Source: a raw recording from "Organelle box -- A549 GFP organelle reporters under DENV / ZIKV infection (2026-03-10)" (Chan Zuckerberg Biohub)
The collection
Live A549 human lung adenocarcinoma cells, each well carrying one GFP-tagged organelle marker, were imaged in 3D every 6 hours in two uninfected wells, a Dengue-virus well and a Zika-virus well, so that organelles and label-free cell structure can be compared across conditions.

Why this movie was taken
It is one field from uninfected well B3, a control for the infected wells with the same marker. Nobody chose it for what it shows. Left panel: GFP-tagged ACTB, marking the actin cytoskeleton, as the archive's maximum projection, which may not span the full cell depth; gamma 0.7, fixed contrast, brightest parts can saturate. Right panel: label-free phase of the same field, one plane, reconstructed from brightfield. Spinning-disk confocal, 0.353 µm per pixel. There are only 4 frames, at 0, 6, 12 and 18 h after the first; cells may move, divide or detach unseen between them. No channel reports infection. Bleaching, drift and focus are uncorrected. Fields of one well may overlap and are not independent replicates.

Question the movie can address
How do the shape, number, position and actin-GFP signal of uninfected A549 cells compare between time points over 18 h?

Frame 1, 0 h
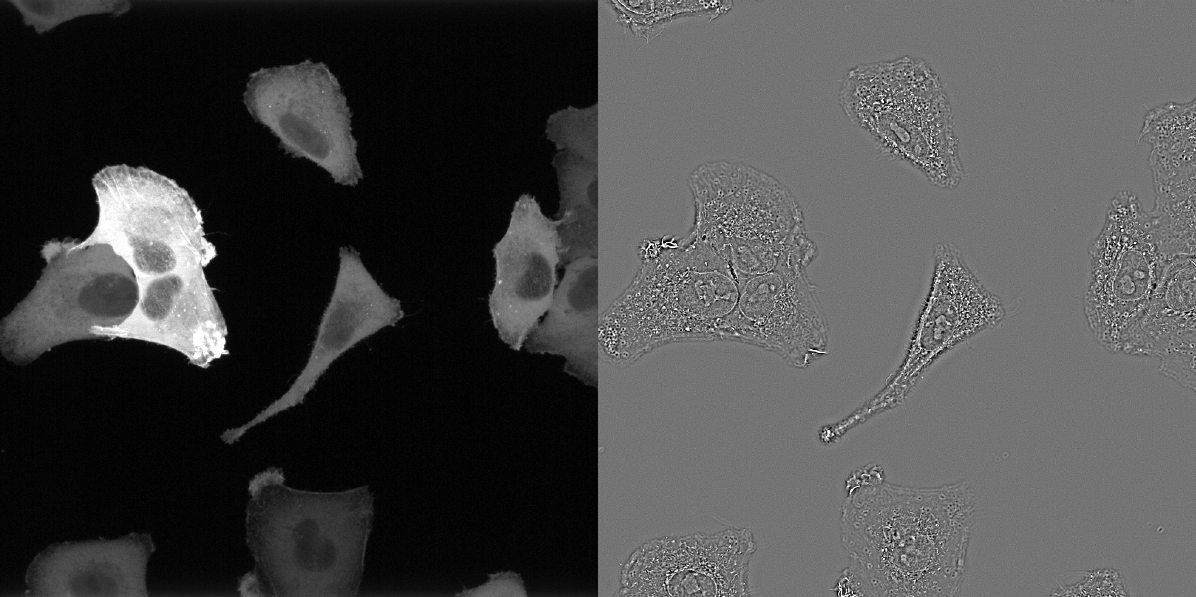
These A549 lung carcinoma cells are sparse, spread and attached, and the actin cytoskeleton sets their shape. Actin cycles between soluble monomers and filaments: branched networks push the leading edge outward, while myosin-bound bundles pull against adhesions and draw the rear in. GFP-ACTB reports both pools, so the even cytoplasmic haze is probably largely unpolymerised actin, and nuclei appear darker because they hold less of it. With no virus in this well, the 6-hourly frames test how much shape, position, number and actin signal vary in uninfected cells.

Tagged-actin level already differs greatly between cells. In the small cluster, the brightest territory carries straight bundles resembling stress fibres behind its broad, fan-shaped margin, and dense actin patches at its edges, probably ruffles or folded protrusions. Its two nuclei lie close together with no clear border between them, so it could be one binucleate cell or two tightly joined sisters. A dimmer neighbour abuts it along a sharp curved contact.

The isolated cell beside the cluster is polarised, with a wide end near the nucleus and a long, thin tail, as in migrating cells whose rear is slow to release; one frame cannot show its direction. No cell in view is clearly rounded for mitosis.

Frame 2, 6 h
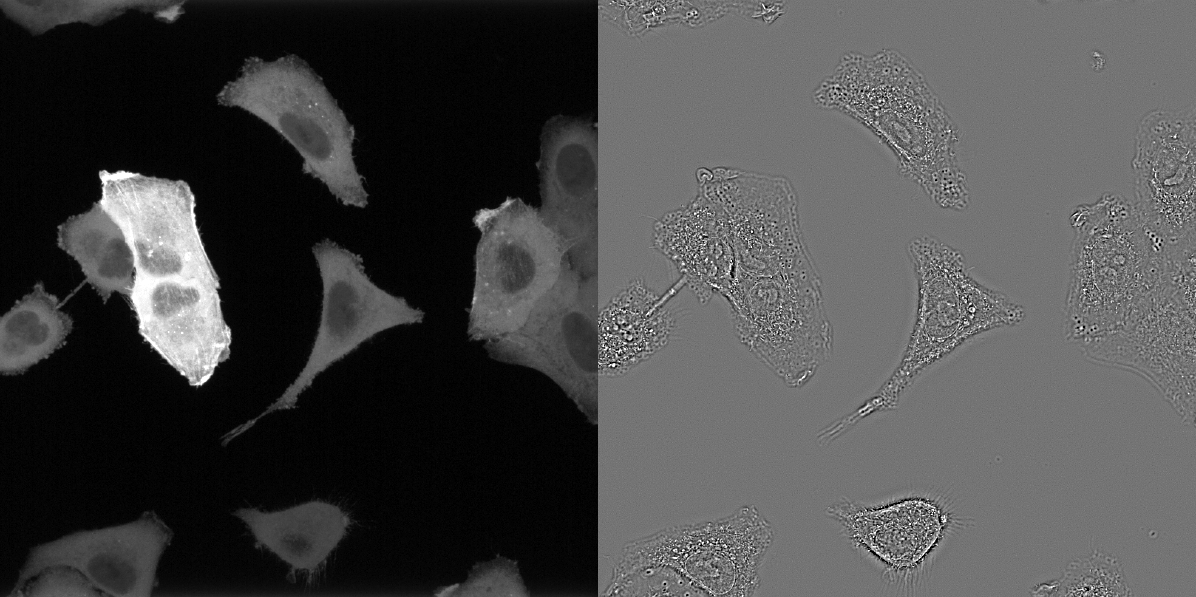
The dim neighbour of the bright cell probably divided unseen. At 0 h it was one large cell whose single nucleus covered about 250 µm²; now a smaller cell holds the same contact, and a second of similar actin level lies further out, joined to it by a thin, straight strand. Their nuclei cover only about 120 and 130 µm². That fits daughters still linked by a cytokinetic bridge, though an incoming cell with a retraction fibre or nanotube could look similar.

The bright territory has elongated while keeping its area near 1,900 µm²: its fan-shaped margin is gone, and dense actin has largely left one corner and now concentrates at the opposite end, so its protrusions are turning over. Its two nuclei stayed about 14 µm apart with no border visible between them, which still allows either one binucleate cell or two tightly joined sisters.

The polarised cell widened and extended its front corner by about 7 µm while its tail tip stayed anchored and thinned into fibres, marking that tail as the slow-releasing rear. Below it, a once broad cell is now compact and fringed with probable retraction fibres; contraction, mitotic entry or post-division respreading are all possible.

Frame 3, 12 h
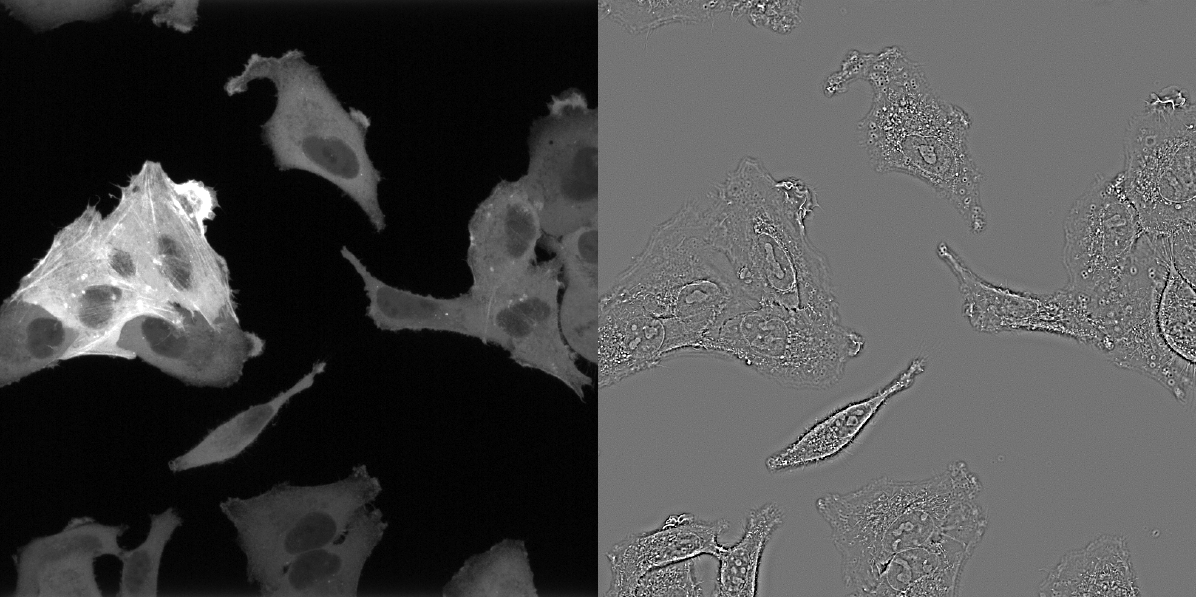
The bright territory has respread by about a third, to roughly 2,500 µm², and its tension-bearing actin has reorganised. Long bundles resembling stress fibres now converge on a pointed apex, probably anchored by strong adhesions, while dense actin sits in a ruffle beside it. The two large nuclei have moved from about 14 to 31 µm apart and the margin is notched between them, which favours two tightly joined cells. A third, smaller shadow shows no nuclear outline or nucleoli in phase, so it is probably a thin region.

Two dim cells, probably the presumed sisters, flank this territory without a visible strand between them. Bright fibres cross one dim nucleus, so the cells overlap.

Division probably continued elsewhere. Where the polarised cell stood, there are now a free spindle-shaped cell and an elongated cell touching the neighbouring group; an unseen division would explain both, but migration could too. Near the earlier compact cell lies a broad, two-nucleus territory, cleft on both sides, fitting mitosis then respreading, if it is the same cell. In the lowest cluster, a one-nucleus cell has given way to two bodies joined by a narrow bridge, also fitting division. A rounded cell fringed with retraction fibres, cut off by the field edge beside the neighbouring group, may be in mitosis.

The uppermost cell kept one nucleus, now larger, and drew in one flank, leaving a hooked arm while spreading elsewhere.

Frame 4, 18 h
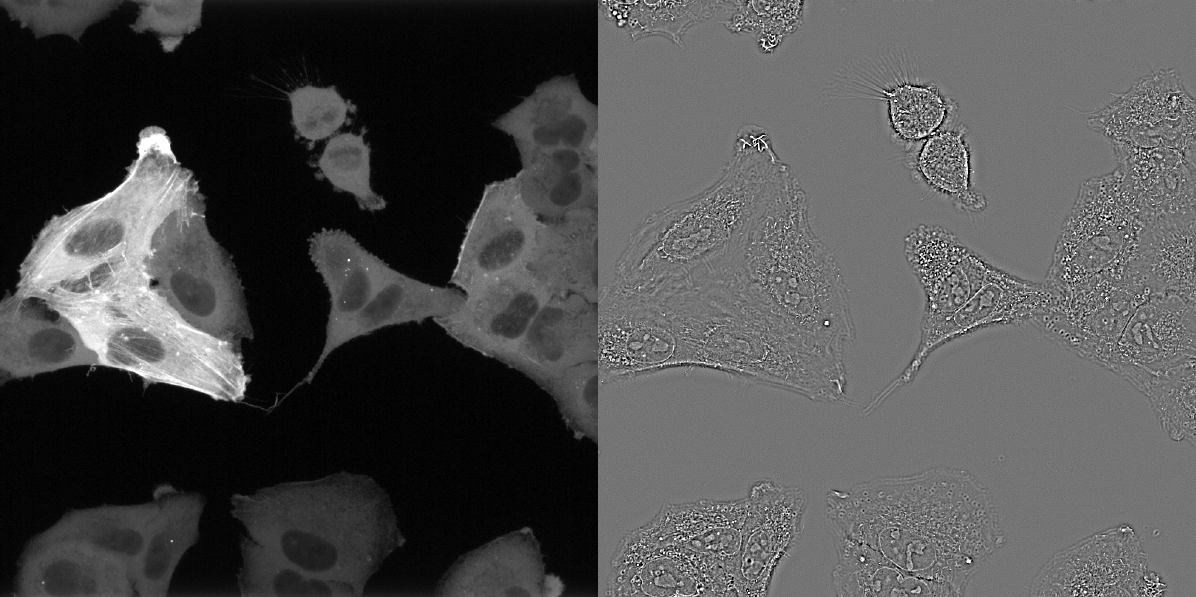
The uppermost cell has almost certainly divided. In its place sit two small, rounded cells of similar actin level, pressed together and edged with blebs. Retraction fibres fan out from one toward ground the mother's hooked arm had covered; in other cells such fibres mark the mother's footprint and guide daughter respreading (PMC7614879). The lower cell's bar-like nuclear shadow suggests compact chromatin late in mitosis or soon after, with respreading still to come.

In the group to which the two-nucleus body is linked, a second division probably finished unseen: a flat cell with one large nucleus has given way to two apposed cells of similar actin level with lobed nuclei, already spread. The rounded cell at that group's edge is gone, so it has respread, moved or detached.

The bright territory now looks like at least two cells, its large nuclei about 40 µm apart. One bears a dense actin cap, probably a ruffle, at the apex; the other extends stress-fibre-like bundles to a new corner. A dim cell, probably the one previously below, now lies along the outer side, so neighbours slid past each other while staying in contact.

The free spindle cell is gone from its site; the two-nucleus body trails a thin tail back toward it, ending in a thread that reaches the bright territory's new corner. The spindle cell probably migrated and joined the elongated cell, though division of the elongated cell is possible. Division and motility alone thus reshape these uninfected cells substantially within 6 h.

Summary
Actin protrusion, actomyosin contraction and adhesion set the shape of these uninfected A549 cells, and the cytoskeleton is rebuilt whenever a cell divides. At 0 h all clearly visible cells were spread. By 6 h the dim neighbour of the bright territory had probably divided, leaving two bodies joined by a strand with nuclei about half the mother's area, and a broad lower cell had become compact with retraction fibres. By 12 h a cleft two-nucleus territory lay near that site, the lowest cluster held two bridged bodies, and the polarised cell had been replaced by a spindle cell and an elongated cell, possibly its daughters; a rounded cell stood at the field edge. The bright territory had respread, with stress-fibre-like bundles converging on an apex. At 18 h the uppermost cell's site held two small, rounded, blebbing cells, the strongest evidence for division, and a flat cell in the neighbouring group had become an apposed pair. The bright territory now resembled at least two cells, with dense actin capping its apex. A two-nucleus body, tethered to the neighbouring group, trailed a thin tail. All these transitions occurred between frames, so their order and mechanism are inferred.

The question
The movie answers partly. Shape and position clearly change across every 6 h interval. Visible nuclei rise from about ten at 0 h to about twenty at 18 h, and cells cover about 25% of the field at first and 39% at the end. Several probable divisions contribute (12 to 18 h shows the clearest case), but edge-cropped cells, overlap and migration into view make the count approximate. Actin-GFP shows no field-wide trend: the median signal of cells outside the bright territory stays within about 6%. The bright territory remains brightest in all four frames; its median falls by roughly a tenth as it spreads from about 1,900 to 2,800 µm², which could be thinning, and its dense actin relocates. Saturation, possible bleaching, and projection of thin versus rounded cells prevent conclusions about actin amount. Two other uninfected fields also gained covered area, but this small set cannot establish normal variation or any infection effect.

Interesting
1. Stress-fibre-like bundles are most conspicuous here in the brightest territory, but high tagged actin is not enough to produce them: similarly bright cells in another field of this well stay compact and show few long bundles. Spreading and adhesion may matter more. Tagged actin can still contribute, since in rat fibroblasts YFP-actin gave thicker bundles than in untransfected cells (PMC3151273). Test: stain phalloidin and measure bundles against both GFP level and spread area, including untagged cells.

2. Dark gaps in the bright territory at 12 and 18 h resemble extra nuclei, yet phase shows no nuclear outline there, and at 18 h fine actin fibres cross the gap. They are probably thin overlaps or clefts where two cells are pulling apart. Confidence is moderate, because phase covers one plane. Test: add DNA and membrane labels and image every few minutes.

3. The spindle and elongated cells at 12 h may be sisters that came together as the two-nucleus body at 18 h. A line between its nuclei in phase suggests two apposed cells, which would mean reassociation after separation; a binucleate cell, or division of the elongated cell while the spindle cell left, remains possible. Confidence is low to moderate. Test: track lineages at short intervals with a junction marker such as E-cadherin.

